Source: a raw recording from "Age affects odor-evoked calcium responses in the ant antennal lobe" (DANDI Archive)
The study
The authors image odour responses in the antennal lobe of living clonal raider ants (Ooceraea biroi), and ask whether odour coding differs between young, nurse-like workers (about two weeks old) and older, forager-like workers (about two months old). The odours are five general odorants and two alarm pheromones at 3% or 48% in paraffin oil, plus the solvent.

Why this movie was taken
It is one of many recordings in that comparison, not chosen for what it shows. An 18-day-old worker, right antennal lobe, was given 48% ethylpyrazine, a general odorant, triggered from 2.4 to 7.4 s. GCaMP6s, in Orco-positive olfactory sensory neurons, reports calcium in their axons in the glomeruli. Two-photon volumes, 1.21 s apart, 40 frames, 0 to 47.18 s; 0.385 µm per pixel. Up is lateral and right anterior, though the picture may be rotated or mirrored. Top: mean of 4 planes 25-70 µm deep; bottom: 85-130 µm. Left: fluorescence, contrast set separately for each row; right: dF/F against the first 3 volumes (dark grey none, brighter a rise, black a fall). Only 8 of 33 planes are used, so some glomeruli are missed. Planes are aligned in x and y only; depth shifts can give flicker or lobe-wide mottling, and bleaching slow dimming.

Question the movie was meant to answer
Does calcium in the glomeruli change around the odour presentation, and if so where, when and for how long?

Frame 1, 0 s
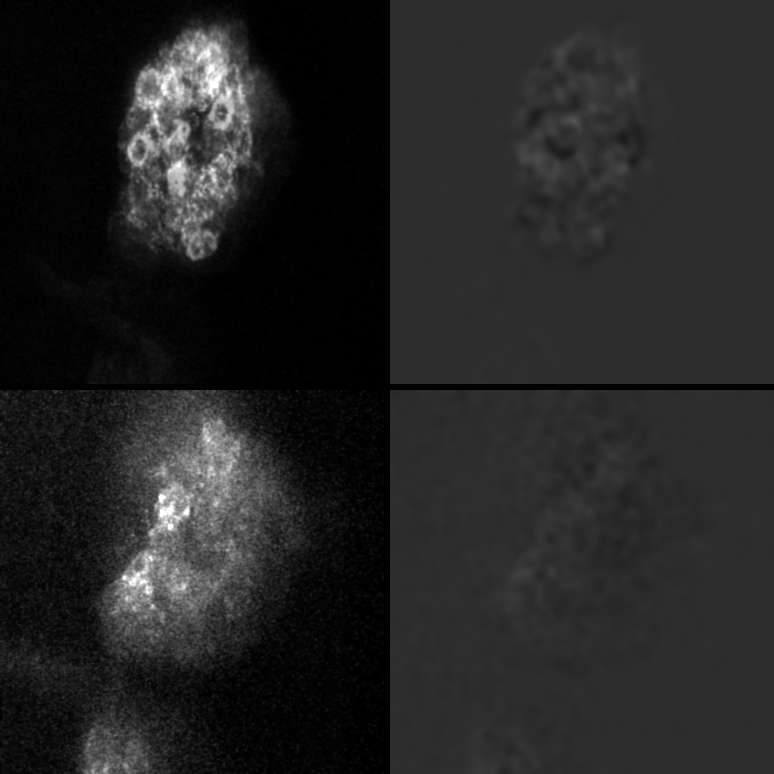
The antennal lobe is the ant's first olfactory relay, where sensory axons from the antenna sort into glomeruli, about 500 in this species from other work. Axons in a glomerulus generally come from neurons sharing an odorant receptor, which forms a cation channel with Orco. An odorant that opens the channel makes the neuron fire; spikes open calcium channels in its terminals, driving transmitter release onto projection neurons and local interneurons. GCaMP6s reports that presynaptic calcium, so projection neurons are not seen, and inhibition would show only if it lowers calcium in the axons.

The experiment asks which glomeruli 48% ethylpyrazine recruits in this young worker, and for how long. A narrow receptor match should light a few glomeruli, a broader one many.

Now, 2.4 s before the odour trigger, the lobe is at rest. The shallower glomeruli appear as bright rims around dimmer cores, as expected if sensory terminals crowd the outer shell, as in other Hymenoptera. This resting glow reflects indicator amount as well as calcium, so bright glomeruli are not necessarily active. The deeper lobe is hazier, with bright clusters along one margin. dF/F shows only faint mottling at both depths and no distinct glomerular rise, though this volume is itself part of the baseline.

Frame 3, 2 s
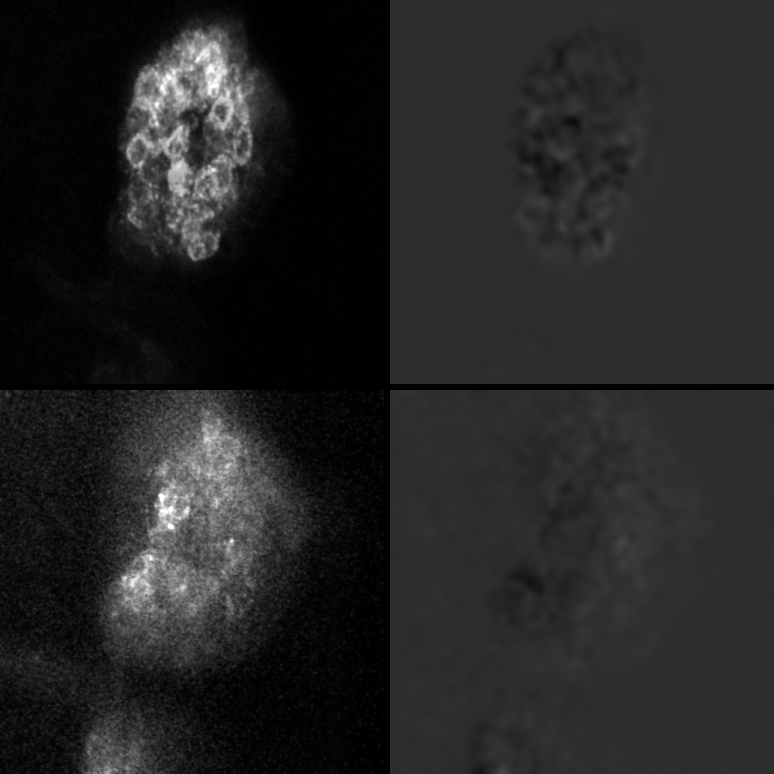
The sensory axons are still at rest: no glomerulus shows a distinct calcium rise as the odour trigger arrives at about 2.4 s. This is the third and last baseline volume, and the odour probably still has to travel to the antenna, cross the cuticle pores and drive spikes along the nerve before terminals in the lobe could respond.

What did change is best explained by brain movement in the living ant, probably from haemolymph pumping or muscle activity. Several shallow glomeruli now show their rims in slightly different cross-section, and dF/F pairs small falls with neighbouring faint rises. In the deeper lobe, one marginal cluster dims while the opposite side brightens weakly, as a depth shift or tilt would produce. Inhibition of spontaneously active axons could also lower calcium, but it would not readily reshape glomerular outlines. This mottling sets the size of change that a real odour response must exceed.

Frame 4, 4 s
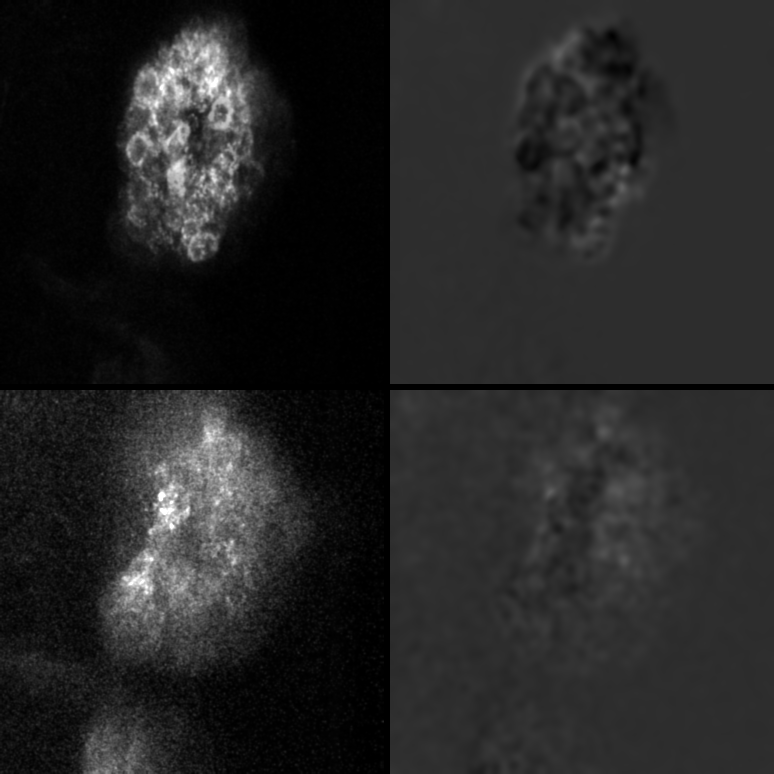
About 1.2 s after the odour trigger, the sensory axons show no clear calcium response: no glomerulus has brightened as a compact unit above the earlier mottling. The vapour may still be reaching the antenna, or the responding glomeruli may lie in planes not shown. Calcium can enter terminals within milliseconds of a spike, but GCaMP6s needs some hundreds of milliseconds to brighten fully, so a response just starting could still be faint.

The shallow lobe instead changes in patches, with falls across much of it and small rises along its nominally anterior-medial margin. There, one ringed glomerulus has broken into speckles, which fits the brain tilting or shifting in depth better than axon firing. One glomerulus on the opposite margin falls yet keeps its ring, so reduced calcium there is possible but unproven. The deeper lobe's weak, diffuse rise has roughly doubled, to about 9% over its anterior half. It had begun before the trigger and still outlines no glomerulus, so movement explains it better than odour.

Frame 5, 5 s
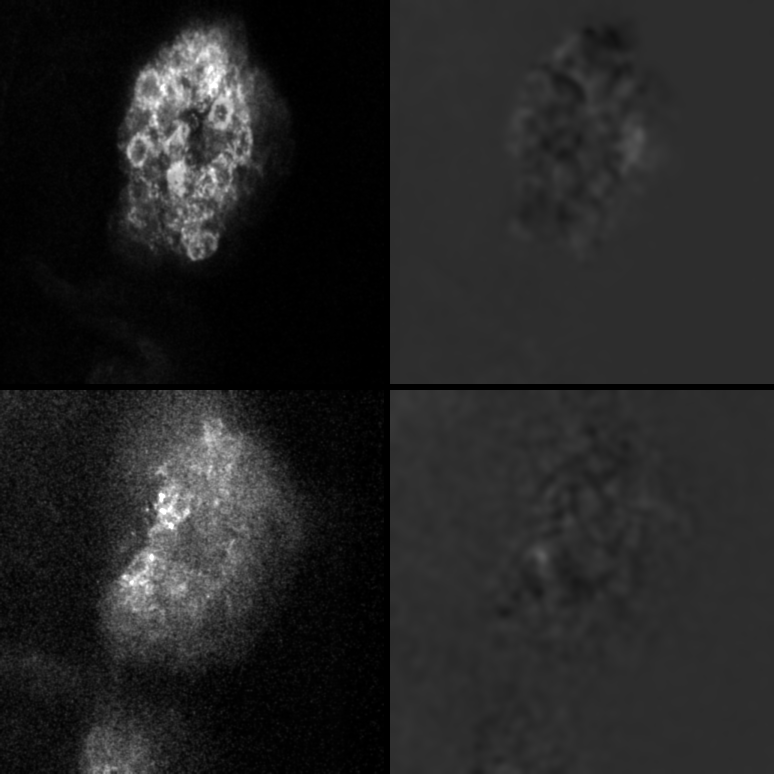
Sensory axons in one shallow glomerulus on the nominally anterior margin may be starting to respond, about 2.4 s into the odour. A patch about the size of one or two glomeruli has risen by roughly 16%, against a baseline wander of about 3%, while most of the shallow lobe has settled back close to its resting structure. In the deeper lobe, a spot has also risen weakly at the edge of one bright cluster. Odour-driven calcium entry could begin this way. The outlines at the shallow margin sharpen too, and small falls flank the deep spot, so a local depth shift is still possible. A real response should persist or grow in the same glomeruli while ethylpyrazine is present.

Much of the earlier mottling has reversed: the speckled glomerulus is ringed again, and the deeper diffuse rise has faded with the odour still on. The glomerulus on the opposite margin has lost its strong fall, which weakens the case for inhibition there. The brain has probably settled back towards its baseline position.

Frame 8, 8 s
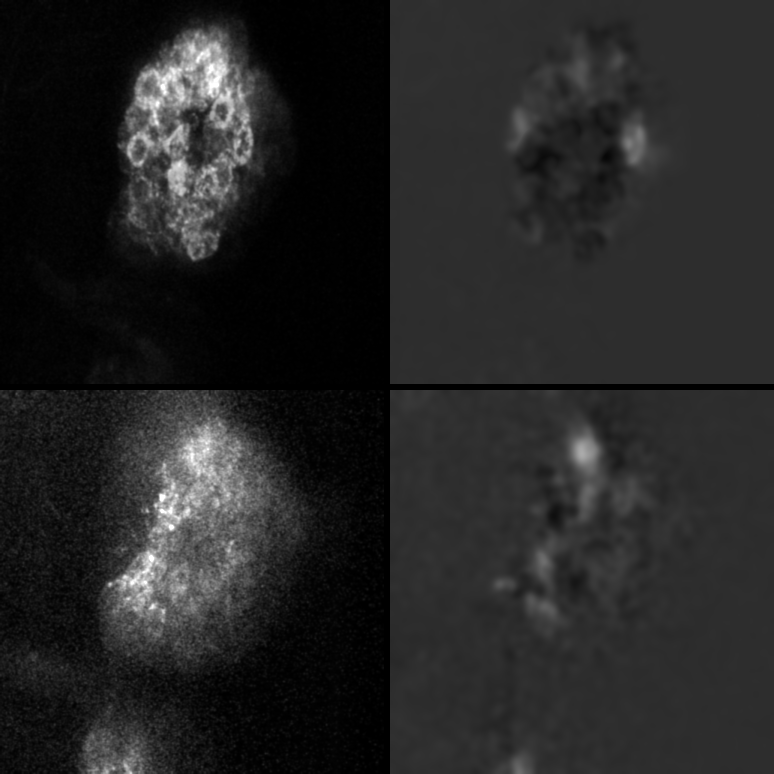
Sensory axons in a deep glomerulus near the lateral end are now responding, probably to ethylpyrazine. Their compact rise went from about 10% at 6 s to 30% at 7 s and 60% at 8 s, making it the strongest change in the sampled planes. Calcium entering terminals as spikes arrive would give this steady build-up in one glomerulus-sized unit. It began about 3.6 s after the trigger, so much of the delay is probably vapour travelling to the antenna.

The shallow glomerulus on the anterior margin started earlier, reached about 30% by 6 s, and holds as a ring matching its terminal-rich rim. Smaller rises are building along the deep medial clusters, the shallow lateral end and the opposite shallow margin, so ethylpyrazine may recruit several glomeruli at different strengths.

Movement could contribute, since the shallow ring sharpened and the deep clusters changed shape. Yet the deep tissue outside these rises has kept nearly the same fine structure since 5 s, which a large depth shift should have altered. A structure medial to the lobe also brightened with the same timing, so it may belong to the response rather than measure drift.

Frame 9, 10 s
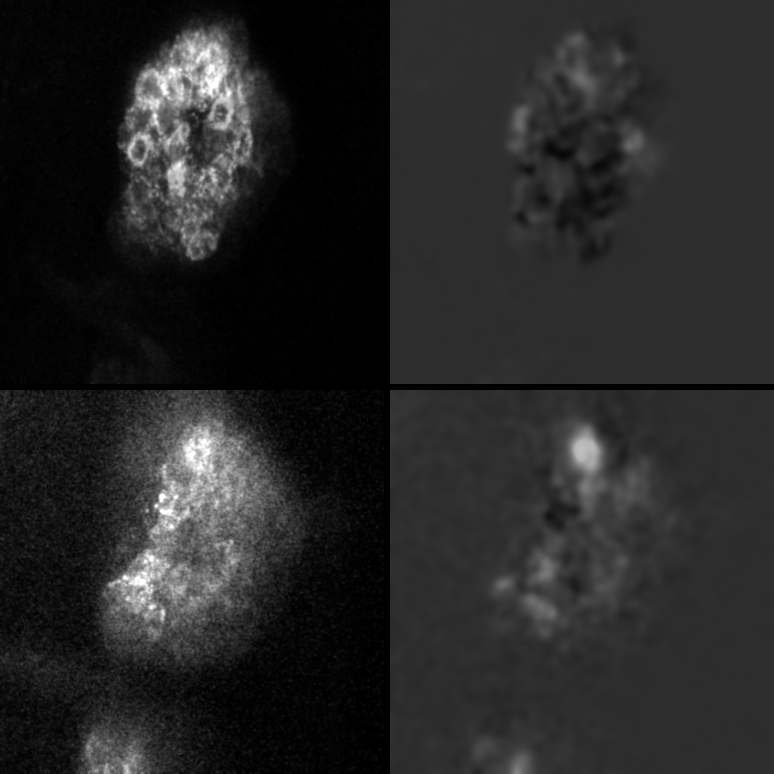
Sensory axons in the deep lateral glomerulus are still gaining calcium, about 2 s after the nominal odour end. Their rise has reached about 85%, and a patchy bright rim now stands out around a dimmer core, as terminals crowding the glomerulus's shell would show when active. Slow GCaMP6s decay could prolong a signal but not make it grow, so the axons are probably still firing on vapour lingering at the antenna or in its pores.

This is better explained by odour than by a glomerulus sliding into view. In a repeat trial of this ant with ethylpyrazine, the matching glomerulus lit up as a ring over the same seconds, while in a propionic acid trial it did not.

Other sites grew in the same volume: the deep medial clusters rose to about 25-35%, and patches anterior to the lateral glomerulus and at the shallow lateral end strengthened. Ethylpyrazine therefore appears to drive one glomerulus strongly and several more weakly. The shallow anterior glomerulus dipped and its ring broke up slightly, which brief movement explains, since odour-driven axons elsewhere were still brightening. Local falls through the shallow centre show that some displacement is superimposed.

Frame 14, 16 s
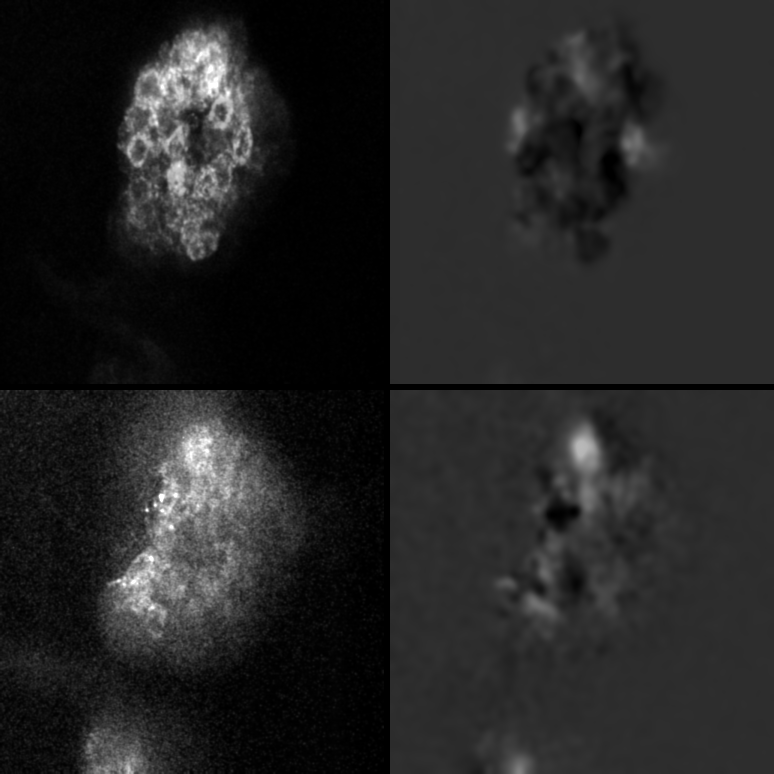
The sensory axons in the deep lateral glomerulus have passed their calcium peak: the rise stood near 90% at 11-12 s and has eased to about 75%, some 8-9 s after the nominal odour end. GCaMP6s decay usually takes a second or a few, so it alone should not hold a plateau this long. The axons probably kept firing on ethylpyrazine lingering in the antennal pores, or cleared their calcium slowly. In Drosophila, sensory axon calcium can also outlast the odour (PMC5960692).

The weaker deep rises, in the medial clusters and anterior to the lateral glomerulus, peaked at about the same time and are falling too. So is the structure medial to the lobe. Such a shared rise and decline is what one common stimulus would produce.

Movement is superimposed. The marginal cluster next to the deepest fall has resolved into separate puncta, favouring displacement over inhibition there, and falls have deepened across the shallow lobe, probably with some bleaching. The shallow anterior glomerulus has regained its ring and kept a rise of about 30%, so its ring breaking up did not mark an ending response.

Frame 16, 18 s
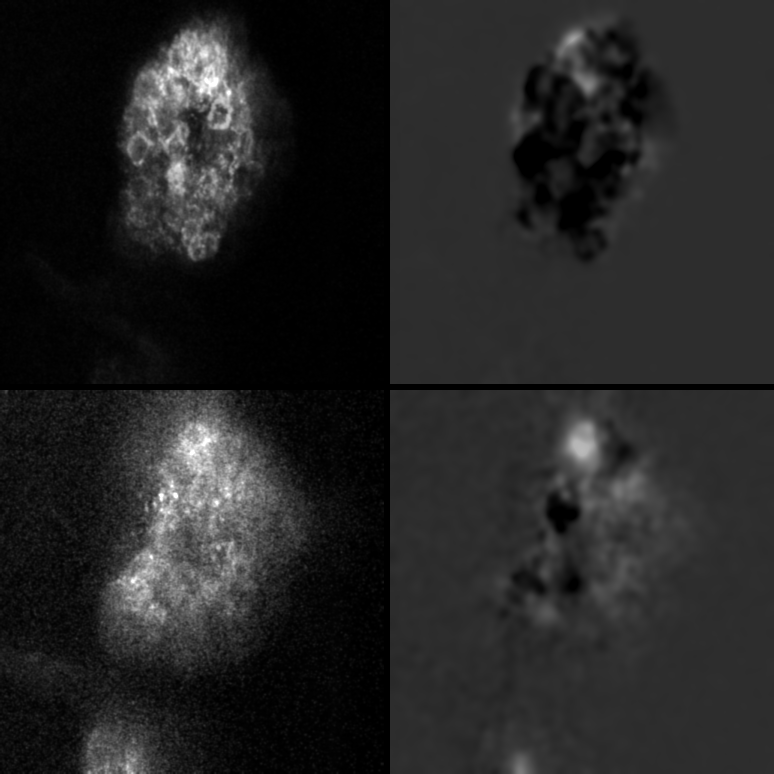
The ant's brain most likely moved abruptly in depth between 17 and 18 s, after almost no change from 16 to 17 s. Within one volume, falls spread across most of the shallow lobe, several ringed glomeruli lost their outlines, the lower deep marginal cluster dimmed, and new puncta appeared in the deep anterior half. Lobe-wide presynaptic inhibition could lower axonal calcium, but it would not bring new terminals into view while blurring others, and it would be late, about 10 s after the odour ended.

The shallow anterior glomerulus lost its ring and its rise together, as terminals leaving the imaged planes would. This shows that its signal is sensitive to depth, but does not say whether its rise during the odour was calcium.

The deep lateral glomerulus kept its rise at about 75% while its texture shifted. A signal made by depth alone should have changed with a jump this large, so sustained calcium in its axons is the better reading. The shallow lateral rise lying roughly above it more than doubled at its outer end, but its onset with the jump points to displacement, not new firing.

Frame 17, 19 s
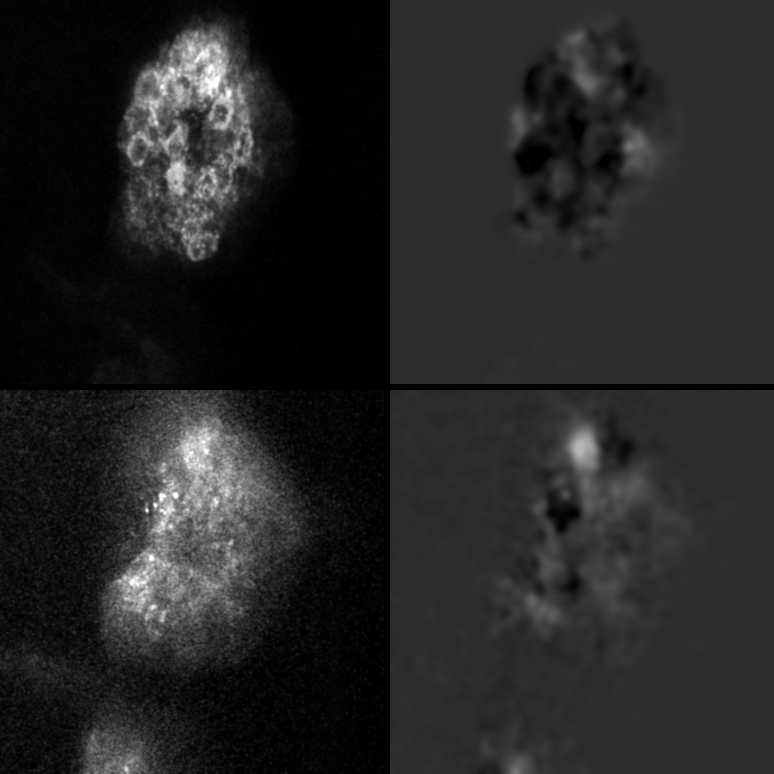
The ant's brain has largely sprung back from the jump at 18 s. Within one volume, the shallow glomeruli regained their outlines, their widespread falls shrank, the lower deep marginal cluster brightened again and the new deep anterior puncta faded. This joint reversal of structure and signal supports a transient movement, probably muscular or haemolymph-driven, over lobe-wide presynaptic inhibition, which would not restore outlines.

The shallow anterior glomerulus recovered its ring and its rise together, so its signal depends strongly on depth. Axonal calcium could still be raised there and simply be back in view, but its return is not new firing. The shallow lateral rise weakened as the brain returned, which also fits displacement.

The deep lateral glomerulus passed through both movements with only a slow loss, to about 70%, some 12 s after the nominal odour end. Calcium still high in its axons explains this better than a changed depth. The structure medial to the lobe also ignored both movements and keeps easing down, following the lateral glomerulus. Falls elsewhere show that the brain may still be slightly off its baseline depth.

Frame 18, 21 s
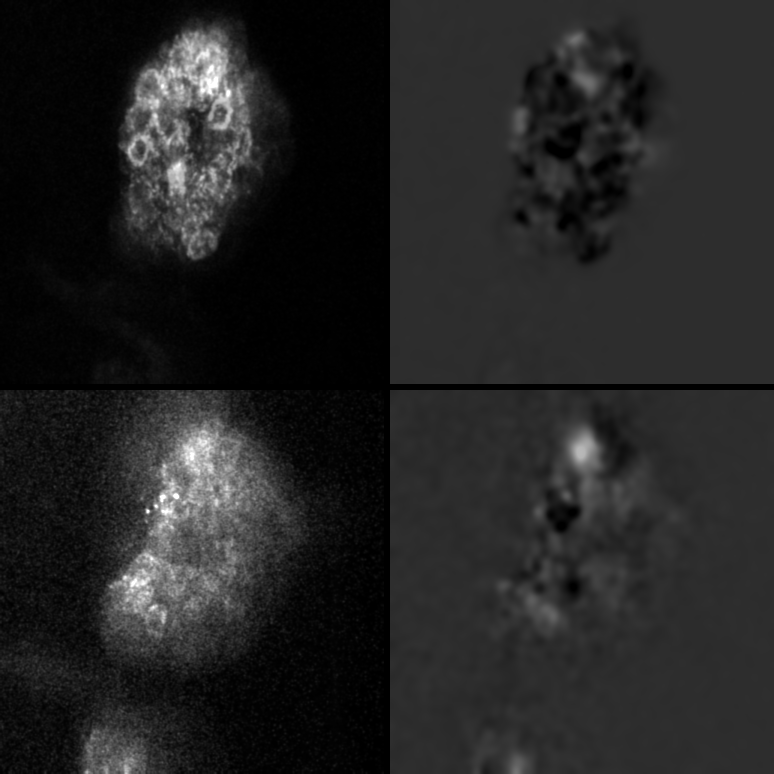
The ant's brain has moved again, so its return at 19 s was not a lasting settling. The shallow anterior glomerulus has lost its clear ring and most of its rise for a second time, while falls spread through the anterior half and a central ringed glomerulus blurs into speckle. On the opposite margin, a glomerulus has instead regained a bright, complete rim and its deep fall has disappeared. Opposite changes at the two margins fit a tilt or uneven depth shift better than lobe-wide presynaptic inhibition, and they weaken the case for inhibition in that posterior glomerulus.

Deeper, a glomerulus near the medial end again shows an open ring of terminals, as it did from about 10 to 17 s before the first jump blurred it, and its modest rise persists. The deep lateral glomerulus is at about 68%, roughly a quarter below its peak, about 13 s after the nominal odour end. Its slow, even decline through a second jolt fits calcium clearing or firing waning in its axons better than a displacement, which should step with the brain.

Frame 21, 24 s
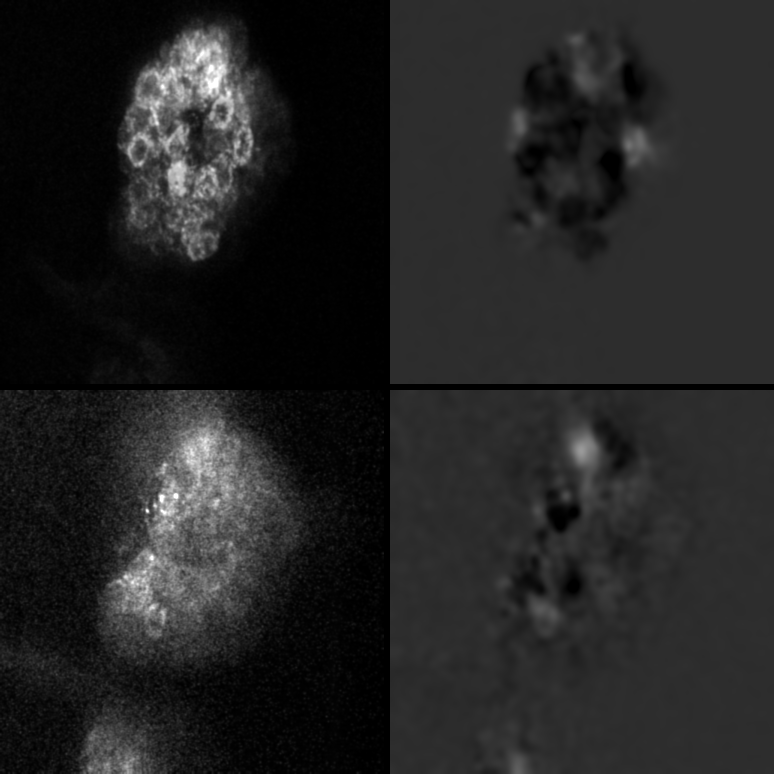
The sensory axons in the deep lateral glomerulus are losing their calcium signal steadily: the rise has fallen from about 68% at 21 s to 50% now, just over half its peak, about 17 s after the nominal odour end. Waning firing and slow calcium clearance would do this as the last vapour leaves the antenna. The deep medial rises and the structure medial to the lobe are fading as well, as expected if one odour drove them, although residual drift and some bleaching probably add to the loss. The lower marginal cluster has dimmed into falls, and the slight fall anterior to the lateral glomerulus persists, so displacement is not absent.

The brain sprang back between 21 and 22 s and then stayed nearly still, the second such return after a jump. The shallow anterior glomerulus regained its ring and its rise together in one volume, and both have held since. What is seen there depends on whether the glomerulus lies in the imaged planes, so calcium beneath it is hard to read. The opposite-margin glomerulus keeps its rim, but a strong fall has returned beside it along with these outlines, again favouring position over inhibition.

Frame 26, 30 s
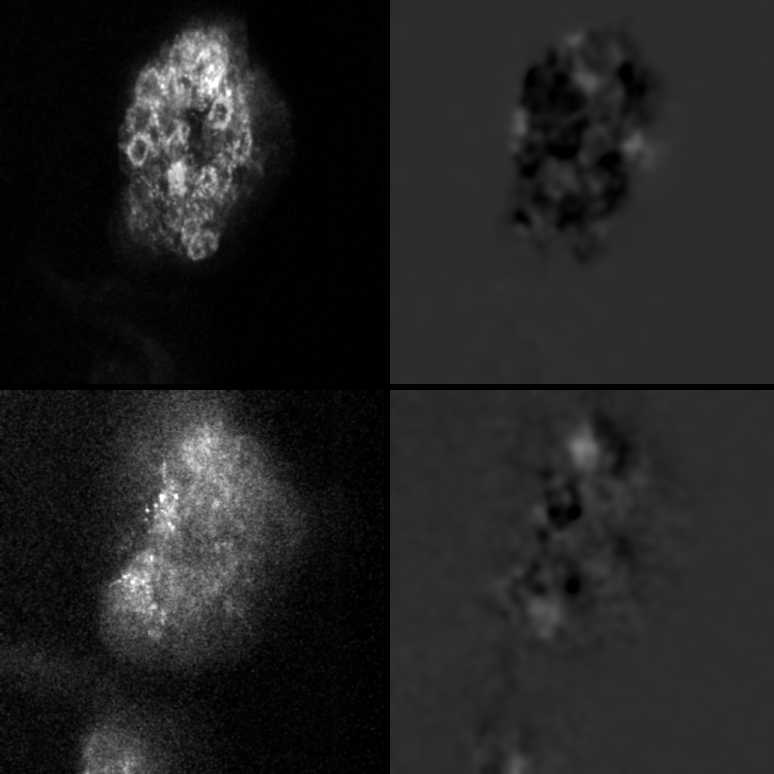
The sensory axons show no new odour-like calcium response, while the deep lateral glomerulus goes on recovering. Its rise has eased from about 50% at 24 s to just under 40%, less than half its peak, about 23 s after the nominal odour end. This smooth decline fits slow calcium clearance or fading spike input better than the brain's jolts, which come and go within a volume or two. Bleaching probably contributes a little.

The brain still shifts briefly. At 25 s falls deepened on the posterior side while the shallow anterior glomerulus's ring grew crisper. This largely reversed by 27 s, and that glomerulus's rise shrank over the following volumes while the lobe stayed nearly still until 29 s. At 30 s its ring was more broken, with little further loss of signal, and falls spread through the lateral and central shallow glomeruli. Depth and calcium cannot be separated in that glomerulus.

Nearer the medial end, the deep ring has broken into puncta while its modest rise stays, showing that a persistent rise does not mean the same terminals remain in view.

